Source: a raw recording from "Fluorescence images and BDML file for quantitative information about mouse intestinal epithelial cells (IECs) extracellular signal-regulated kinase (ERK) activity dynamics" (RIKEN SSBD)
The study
The authors imaged ERK activity in mouse small-intestinal epithelium, in a living mouse and in organoids, and tested the effects of TPA, EGF and kinase inhibitors. Organoid experiments have a 5-frame baseline and a 30-frame run after addition; many baselines lack their treatment run.

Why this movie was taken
Probably as the baseline before 1 uM PD153035 (EGFR inhibitor) plus 10 uM CP-724714 (ErbB2 inhibitor). This is unsure: the archive says "treated", but the file has the pre-drug format. The organoid is in Matrigel with EGF/Noggin/R-spondin medium and expresses the nuclear FRET sensor EKAREV-NLS (two-photon, 840 nm). Left, grey: sensor brightness, showing nuclei. Right: FRET/CFP ratio, blue (1.08, lower ERK activity) to red (1.63, higher), dimmed by brightness; the range is specific to this movie. Top: maximum projection of 21 planes 4 um apart, ratio from the brightest plane, so depths are merged. Bottom: plane 10 alone. 0.497 um/pixel; 5 frames, 60 s apart, 0 to 4.0 min. Drift is uncorrected, channel order is inferred, and colour outside nuclei does not report ERK.

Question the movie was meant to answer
What is the ERK sensor ratio in individual nuclei of this organoid, and does it change over the 4 min?

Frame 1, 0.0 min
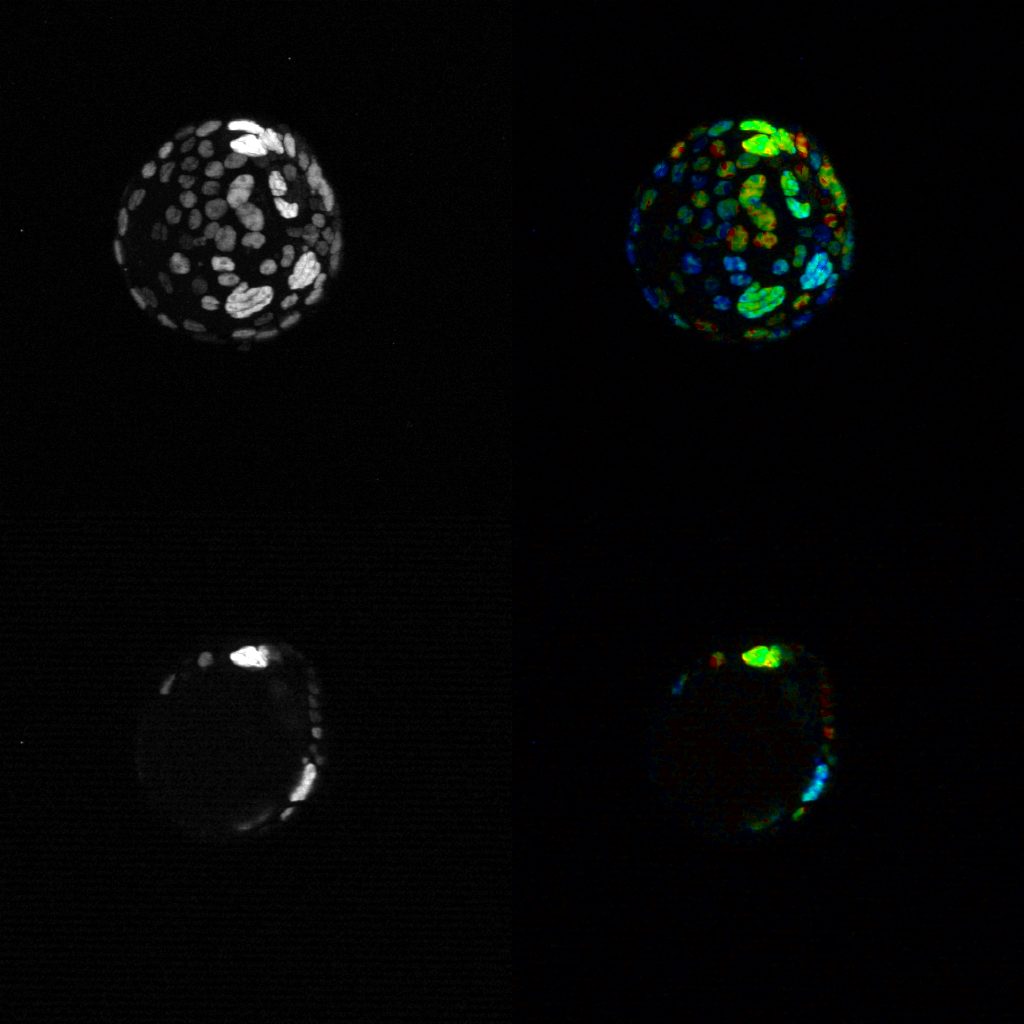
This organoid is a closed cyst of mouse intestinal epithelium: a thin, apparently single-layered wall surrounds a fluid-filled lumen, shown by the empty centre and thin rim of nuclei in the single plane. No crypt buds are evident. Edge-on nuclei lie flat along the wall, probably because the epithelium is stretched. Some much larger, brighter nuclear bodies could be enlarged nuclei or tightly packed groups with high sensor expression; brightness alone says nothing about ERK.

EGF in the medium, and ligands the cells make themselves, can activate EGFR and its partner ErbB2, which signal through Ras, Raf and MEK to ERK. Active ERK phosphorylates EKAREV-NLS, folding it into a higher-FRET form, while phosphatases reverse this, so the ratio reports the nuclear balance between them. Blocking both receptors would test how much ERK activity depends on them, but this file is probably the baseline beforehand.

ERK activity now appears uneven despite the shared medium. Low-ratio nuclei sit beside intermediate and high ones, and the large bright bodies range from low-intermediate to intermediate. Differing receptor signalling or pulses caught at different phases could explain this. Dim nuclei have speckled, noisy ratios, so the bright ones are the safer evidence. One frame cannot separate stable differences from pulses.

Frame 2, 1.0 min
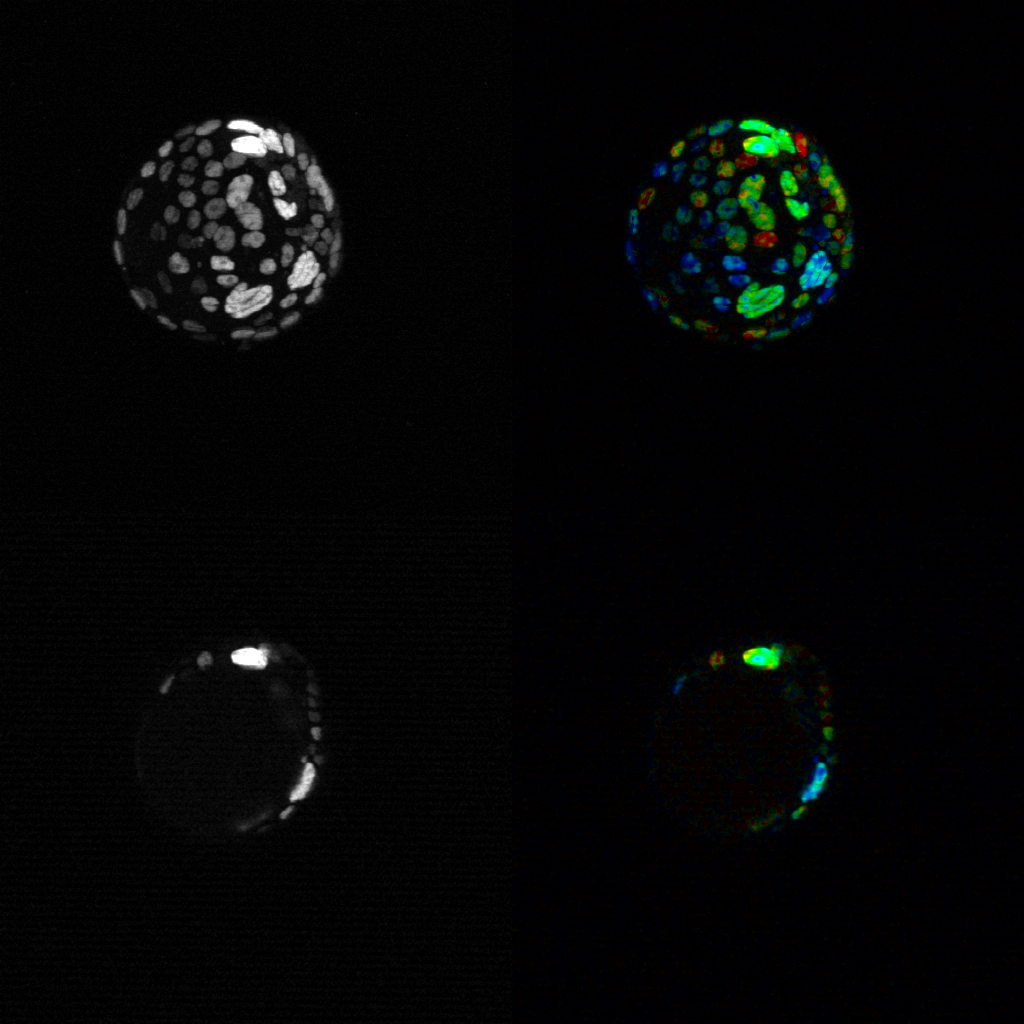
Most cells keep their own ERK level over this minute, so the unevenness is not just pixel noise. The large low-ratio body near the wall stays at about 1.20 and the larger one below it at about 1.3, and the small low-ratio nuclei between them also stay low.

A few mid-brightness nuclei do shift, and in opposite directions. The largest rise is in a nucleus tucked against the brightest body, which goes from intermediate (about 1.37) to near the top of the range (1.60) in both of its halves, so the whole cell seems to have switched toward MEK. In one adjacent pair that began fairly high, one nucleus rises from 1.50 to 1.60 while its neighbour falls from 1.46 to intermediate, about 1.36. A small nucleus in the wall near the large low-ratio body drops from 1.55 to 1.41, and also falls in the single plane. A shared stimulus or a drug acting on every cell should push neighbours the same way, so this looks more like cell-by-cell changes in the balance of kinase and phosphatase, perhaps pulses driven by local EGFR ligand. Noise remains possible for the smaller shifts.

The brightest body and the two bright bodies packed against it dip together by about 0.06. Such a small step in unison could be an acquisition effect as easily as shared signalling.

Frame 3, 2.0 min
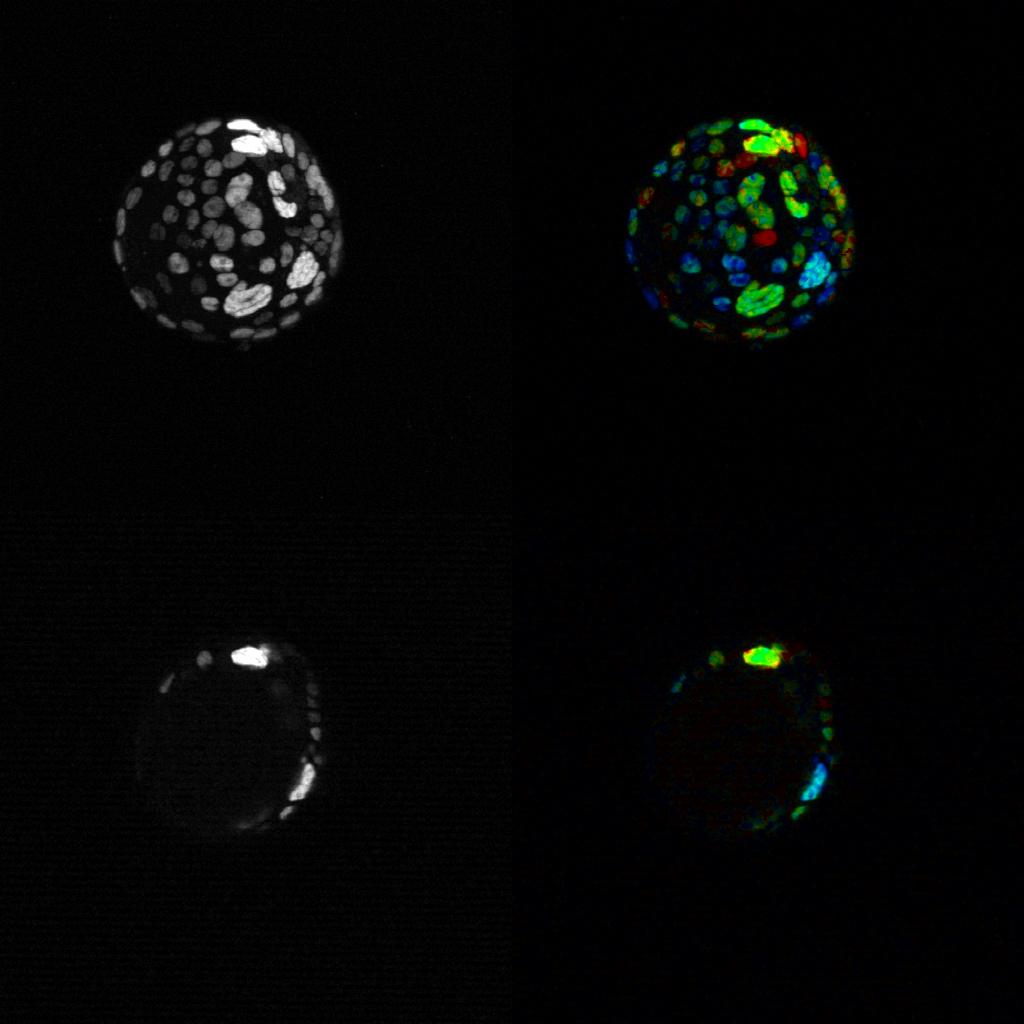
The epithelium keeps its patchwork of ERK activity, and the earlier rises now look more credible. In the adjacent pair that diverged, the rising nucleus is uniformly at the top of the range and its neighbour stays intermediate. The nucleus beside the brightest body also stays near the top, at about 1.62. A change that lasts two frames in a fairly bright nucleus is harder to put down to noise. These cells may be in a pulse, with MEK briefly outrunning the phosphatases; in mammary epithelial cells isolated ERK bursts last 20 to 30 min (PMC6387119), so we might not yet see the end.

New rises begin in the top wall: a flat nucleus next to the bright cluster goes from about 1.23 to 1.36, and a rim nucleus further along from 1.13 to 1.21. Directly beside the first of these, a small nucleus moves the other way, from high (1.52) to intermediate (1.42) in both the projection and the single plane, so merged depths alone do not explain it. The wall nucleus near the large low-ratio body falls a second time, to about 1.33. The brightest body recovers from its dip. The low-ratio nuclei and two large lower bodies hold steady, with no shared fall of the kind a receptor block might cause.

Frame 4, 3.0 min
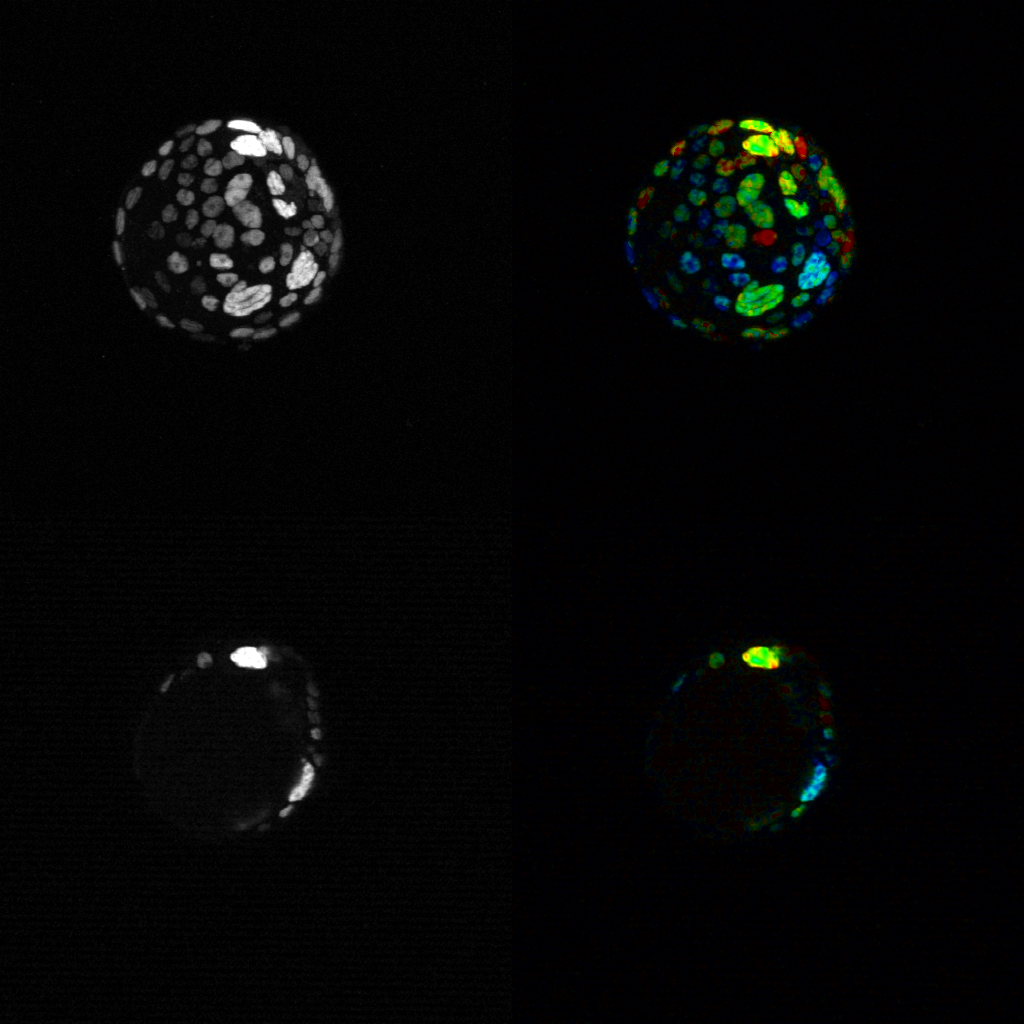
Two cells in the top wall are now clearly raising their ERK activity: the flat nucleus next to the bright cluster climbs from about 1.36 to 1.51, and the rim nucleus further along from 1.21 to 1.34. Both halves of each nucleus rise together, which fits MEK gaining on the phosphatases better than speckle. The adjacent-pair cell that rose early stays at the top of the range, with its neighbour still intermediate. The nucleus beside the brightest body, which rose equally early, has instead started down, from 1.62 to 1.52, so its activation may already be ending.

Elsewhere, ERK activity falls in individual cells. The elongated nucleus beside the large low-ratio body drops from intermediate (1.36) to low (1.21). The small nucleus in the nearby wall falls for a third successive minute, to about 1.27, in both the projection and the single plane, so noise or depth merging is unlikely to explain its decline from 1.55. The small nucleus near the top also keeps falling, to 1.37. Phosphatases are probably outpacing MEK in these cells.

The brightest body reads slightly higher, within the flicker seen before, and most other cells hold their level. These mixed directions still argue against a shared fall in receptor signalling.

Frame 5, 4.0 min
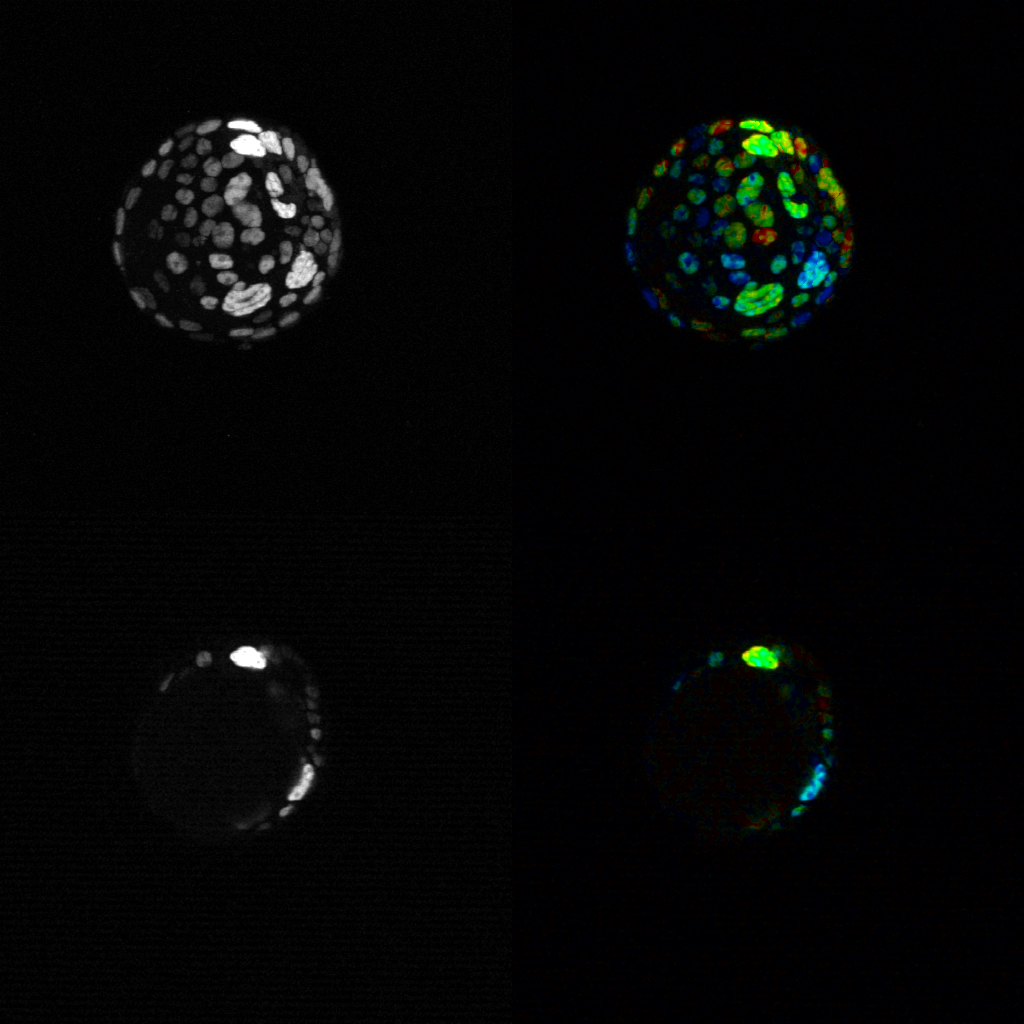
One cell has now gone through a complete rise and fall of ERK activity. The nucleus beside the brightest body, near the top of the range at 1.0 and 2.0 min, returns to about 1.36, where it began. That is brief beside the 20 to 30 min bursts of mammary epithelial cells (PMC6387119), though close to the 6 min pulses typical of mouse embryonic stem cells, where none was shorter than 3 min (PMC8918804). The adjacent-pair cell may also be starting to lose activity: its nucleus is mottled and eases to about 1.57, still among the highest.

The two top-wall cells keep rising, to about 1.55 and 1.45, while the small nucleus next to the first falls again, to 1.24 in both projection and single plane. These two neighbours have nearly exchanged levels over the movie, which a shared signal or drift in the detector would not produce. The elongated nucleus beside the large low-ratio body slips to 1.16, and the falling wall nucleus near it levels off. Two small nuclei close by rise by about 0.1, which one interval cannot separate from noise.

The brightest body dips within its earlier flicker, the paired elongated bodies move slightly in opposite directions, and the two large lower bodies barely change. Average ERK activity is where it started. The movie therefore gives no clear sign of tissue-wide EGFR/ErbB2 inhibition, consistent with a baseline, but it is too short to exclude a slow drug effect.

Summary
This organoid is a closed cyst of intestinal epithelium, about 110 um across, around a fluid-filled lumen, with no evident crypt buds. In such cells, EGFR and ErbB2 signal through Ras, Raf and MEK to ERK. EKAREV-NLS reports the nuclear balance between ERK and opposing phosphatases. From 0.0 min, cells sharing one medium show different ERK levels, and most keep them through 4.0 min, including the large low-ratio body near the wall and the larger low-to-intermediate one below it.

Several cells change independently. A nucleus beside the brightest body rises to near the top of the range by 1.0 min and is back where it began at 4.0 min. In one adjacent pair, a nucleus rises by 1.0 min, stays at the top through 3.0 min and becomes mottled at 4.0 min, while its neighbour falls to intermediate. Two top-wall nuclei climb from 1.0 min to the end; the small nucleus touching the first falls steadily from high to low-intermediate. A wall nucleus near the large low-ratio body falls from 0.0 to 3.0 min, and the elongated nucleus beside that body falls from 2.0 min. These changes are probably local shifts between MEK and phosphatase activity. No shared fall appears.

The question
The movie answers this for the better-lit nuclei. Against the colour scale, nuclei span nearly the whole range: about 1.20 for the large low-ratio body, 1.31 to 1.34 for the larger lower one, and 1.63, the top of the scale, for the paired nucleus that rose. The average of the 40 better-lit nuclei is 1.33 in every frame, and 30 of them vary by less than 0.15. The clearest changes are two rises of about 0.3 (1.23 to 1.55 and 1.13 to 1.45), two falls of about 0.3 (1.54 to 1.24 and 1.55 to 1.27, both also seen in the single plane), a fall of 0.2 (1.36 to 1.16), and one rise and fall (1.37 to 1.62 to 1.36). The dimmest nuclei are too noisy to judge singly. One transient does not establish regular pulsing. Without the treatment run the movie cannot show whether ERK depends on EGFR or ErbB2: in another organoid of this dataset, grown with a Wnt activator, the high nuclei largely faded only some 6 to 10 min after an EGFR inhibitor went in, so four minutes cannot exclude a drug effect.

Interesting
First, some nuclear bodies are several times larger than their neighbours: the two lower ones cover about 190 and 255 square um against a median near 50, and the largest has long internal furrows. They could be polyploid or folded nuclei, or packed groups of nuclei. Their size is clear, but their identity is not. DNA and lamin staining with a membrane marker would tell.

Second, adjacent cells can move in opposite ERK directions; the rising top-wall nucleus and its falling neighbour nearly exchange levels. This could mean cell-autonomous pulses, or feedback that differs between neighbours. Confidence is fairly high for that pair, moderate for the other and low as a general rule. Hour-long tracking in fixed planes, with a phosphorylation-dead sensor as a control for noise, would test it.

Third, low-ratio nuclei seem to gather around the large low bodies, but across the whole cyst neighbours are only weakly more alike than chance, and low nuclei also lie elsewhere. A patch set by local ligand, cell type or stretch is therefore possible but not shown, and depth may contribute. Confidence is low. Spatial statistics across organoids, the same control sensor, phospho-ERK staining and cell-type markers would help.

